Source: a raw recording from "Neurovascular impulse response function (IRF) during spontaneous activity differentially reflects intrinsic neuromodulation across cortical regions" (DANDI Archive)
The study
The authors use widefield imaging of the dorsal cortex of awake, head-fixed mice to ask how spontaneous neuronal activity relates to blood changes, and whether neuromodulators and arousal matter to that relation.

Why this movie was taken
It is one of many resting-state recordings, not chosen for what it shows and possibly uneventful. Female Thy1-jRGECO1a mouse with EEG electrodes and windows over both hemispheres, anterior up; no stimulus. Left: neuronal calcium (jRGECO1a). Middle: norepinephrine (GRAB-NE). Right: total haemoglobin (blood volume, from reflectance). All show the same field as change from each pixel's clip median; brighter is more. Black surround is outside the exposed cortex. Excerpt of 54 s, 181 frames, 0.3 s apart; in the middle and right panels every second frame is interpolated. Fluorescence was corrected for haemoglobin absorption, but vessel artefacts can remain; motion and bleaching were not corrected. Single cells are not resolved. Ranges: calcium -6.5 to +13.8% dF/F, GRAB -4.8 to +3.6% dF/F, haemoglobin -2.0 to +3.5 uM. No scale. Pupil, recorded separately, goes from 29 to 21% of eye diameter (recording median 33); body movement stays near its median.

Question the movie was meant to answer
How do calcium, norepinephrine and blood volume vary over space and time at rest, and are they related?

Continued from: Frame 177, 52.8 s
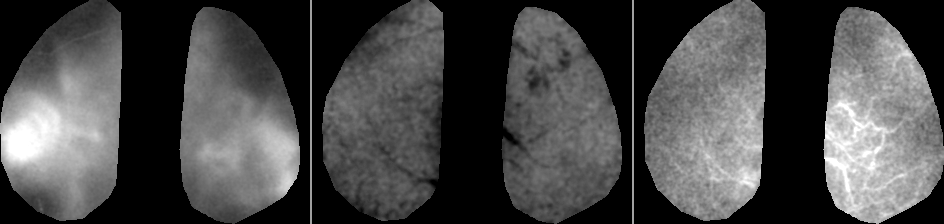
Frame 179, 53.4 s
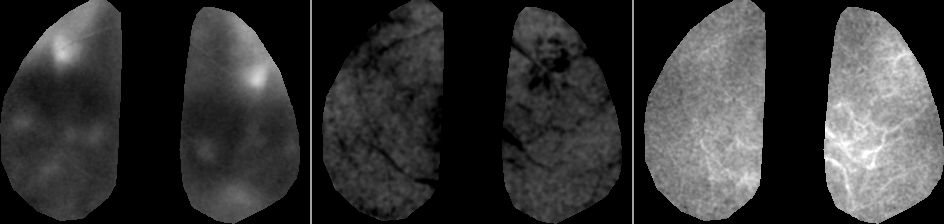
Dilation moves forward in both hemispheres rather than growing overall. The intense lateral pyramidal volley is much weaker by 53.1 s and nearly gone by 53.4 s, while compact, mirrored frontolateral populations switch on and strengthen, leaving only faint central foci. Callosal or shared thalamic drive probably pairs the new foci, whereas the preceding volley was strongly lopsided.

By 53.4 s frontal and frontolateral blood volume rises on both sides, as smaller vessels probably fill after the frontolateral firing at 52.2-52.5 s; the current foci are too recent to be the main cause. Central and posteromedial blood volume, including the arteriole-like branches, fades on both sides as its drive lapses, so the hemispheric averages hardly change and remain unequal. In the hemisphere of the lateral volley, lateral blood volume gains only about 0.15 uM, a weak answer to such intense firing so far.

GRAB-NE darkens almost everywhere by more than 1%, including central cortex where blood volume falls too, so neither instant relief from constriction nor absorption alone accounts for it. The two stay opposed only frontally and laterally. The deepening frontal GRAB-NE spots still lack matching bright haemoglobin vessels, leaving a surface artefact or motion likely there.

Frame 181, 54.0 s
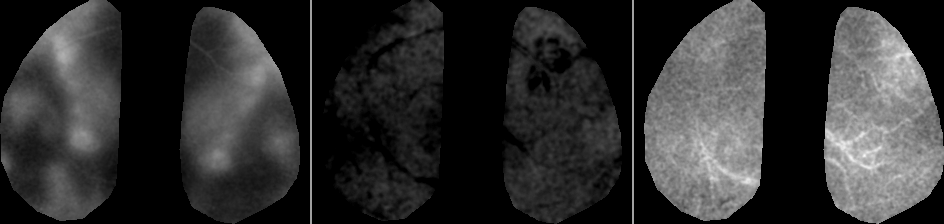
Noradrenergic tone sinks further, but blood volume stops rising overall, so the two no longer move in step across the cortex. GRAB-NE falls most in the lateral cortex of one hemisphere by 54.0 s, by about 1.7%, and this is the one territory there whose blood volume clearly rises, by about 0.3 uM. That local gain follows the territory's intense 52.8 s volley by 1.2 s, so it suits functional dilation, with relief from constriction or residual absorption able to explain the local GRAB-NE fall. Elsewhere norepinephrine falls while blood volume falls or holds, which fits neither pure absorption nor instant relief from constriction, although a delayed relaxation may still follow.

Pyramidal activity reorganises twice. The frontolateral foci collapse by 53.7 s as central-medial, posterior and lateral-edge populations fire in both hemispheres. By 54.0 s posterior cortex quietens, leaving a patch in one hemisphere, while an oblique band links mirrored frontolateral and central-medial foci beside paired lateral patches. Callosal or shared thalamic drive probably maintains this symmetry.

In the hemisphere with lower GRAB-NE, a posterior vessel running toward the midline brightens, perhaps a vein filling after the earlier dilation. Its matching dark GRAB-NE line suggests residual absorption. Opposite, central arteriole-like branches keep fading as their earlier drive lapses.

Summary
Pyramidal populations in the resting cortex fire brief volleys that switch between regions, often in near mirror symmetry, through probable callosal or shared thalamic drive. Vessels often follow locally about 0.6-1.5 s later, as expected of functional dilation: posteriorly at 11.4 s after the 10.2 s volley, medially at 33.6 s after 32.4 s, frontally at 35.1 s, laterally at 37.2 s after 35.7-36.6 s, and across central and posterior cortex after the train of volleys at 40.2-42.0 s and the one at 44.7 s, peaking near 42.6 and 45.6 s. Norepinephrine varies more diffusely, as suits widely branching locus coeruleus axons. It is high near 1.8, 9.0, 16.8 and 23.4 s, each within about 0.6 s of low blood volume, and sinks after 40 s as blood volume rises. But blood volume often turns first, as at 3.0, 8.4 and 46.2 s, so constriction on top of local coupling is possible rather than shown. Norepinephrine falls as the pupil shrinks and returns near its median at 48.0 s before its final low, so bleaching alone cannot explain the decline; falling arousal is likely.

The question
The movie answers partly. Calcium is fast, patchy and mostly bilateral; norepinephrine is broad and slower, with some regional differences; blood volume combines broad swings with local vessel responses. In most regions blood volume correlates with local calcium best at a delay of 0.9-1.2 s (r about 0.3-0.5), lateral cortex included. It correlates with norepinephrine more strongly but negatively (r about -0.8), at zero lag or with blood volume ahead by up to 0.6 s, and less well with norepinephrine ahead. Slow constriction should give the reverse order, unless sensor kinetics delay GRAB-NE. Cause is therefore not shown. Local GRAB-NE dips follow many posterior calcium volleys with the timing of the blood response, and arteriole-like branches darken in GRAB-NE as they fill, so some residual absorption is present. It is probably not the whole story: a norepinephrine-insensitive sensor in another mouse showed vessel lines too but almost no such opposition at zero lag. Interpolation blurs lags, and one short excerpt gives few events.

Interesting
1. Paired firing gives paired but unequal dilation (24.0, 35.1, 52.8 s). The same hemisphere has blood-volume swings up to 1.5 times larger, although its calcium is no stronger, and the other has larger GRAB-NE swings. Vascular reserve could differ, or a poorer window could hide haemoglobin on one side and so leave GRAB-NE under-corrected. The asymmetry is fairly certain, its cause is not. A carbon dioxide challenge and swapped-side stimulation would separate these.

2. Lateral, probably somatosensory, volleys dilate vessels by variable amounts: little after 33.3 s, clearly after 35.7-36.6 and 47.7 s. Over about 25 bursts the norepinephrine level at the burst hardly predicts the response, but its fall afterwards does, so gating by tone level is not supported; a shared cause, relief from constriction or absorption would all fit. Confidence is low to moderate. Whisker or optogenetic stimulation with adrenergic blockade would test it.

3. Populations flip abruptly between firing and deep silence, with volleys about 0.6 s apart (9.0-9.6 s, four at 40.2-42.0 s), while the pupil is small and the body still. This could be drowsy, slow-wave-like cycling rather than quiet waking; head-fixed mice often sleep, with coupling and bilateral correlation strongest in NREM (PMC7758068). But blood volume rises far less than at the sleep transitions described there, and sampling at 0.3 s cannot fix the rhythm. The pattern is clear, the state is a guess. Simultaneous EEG delta power would test it.

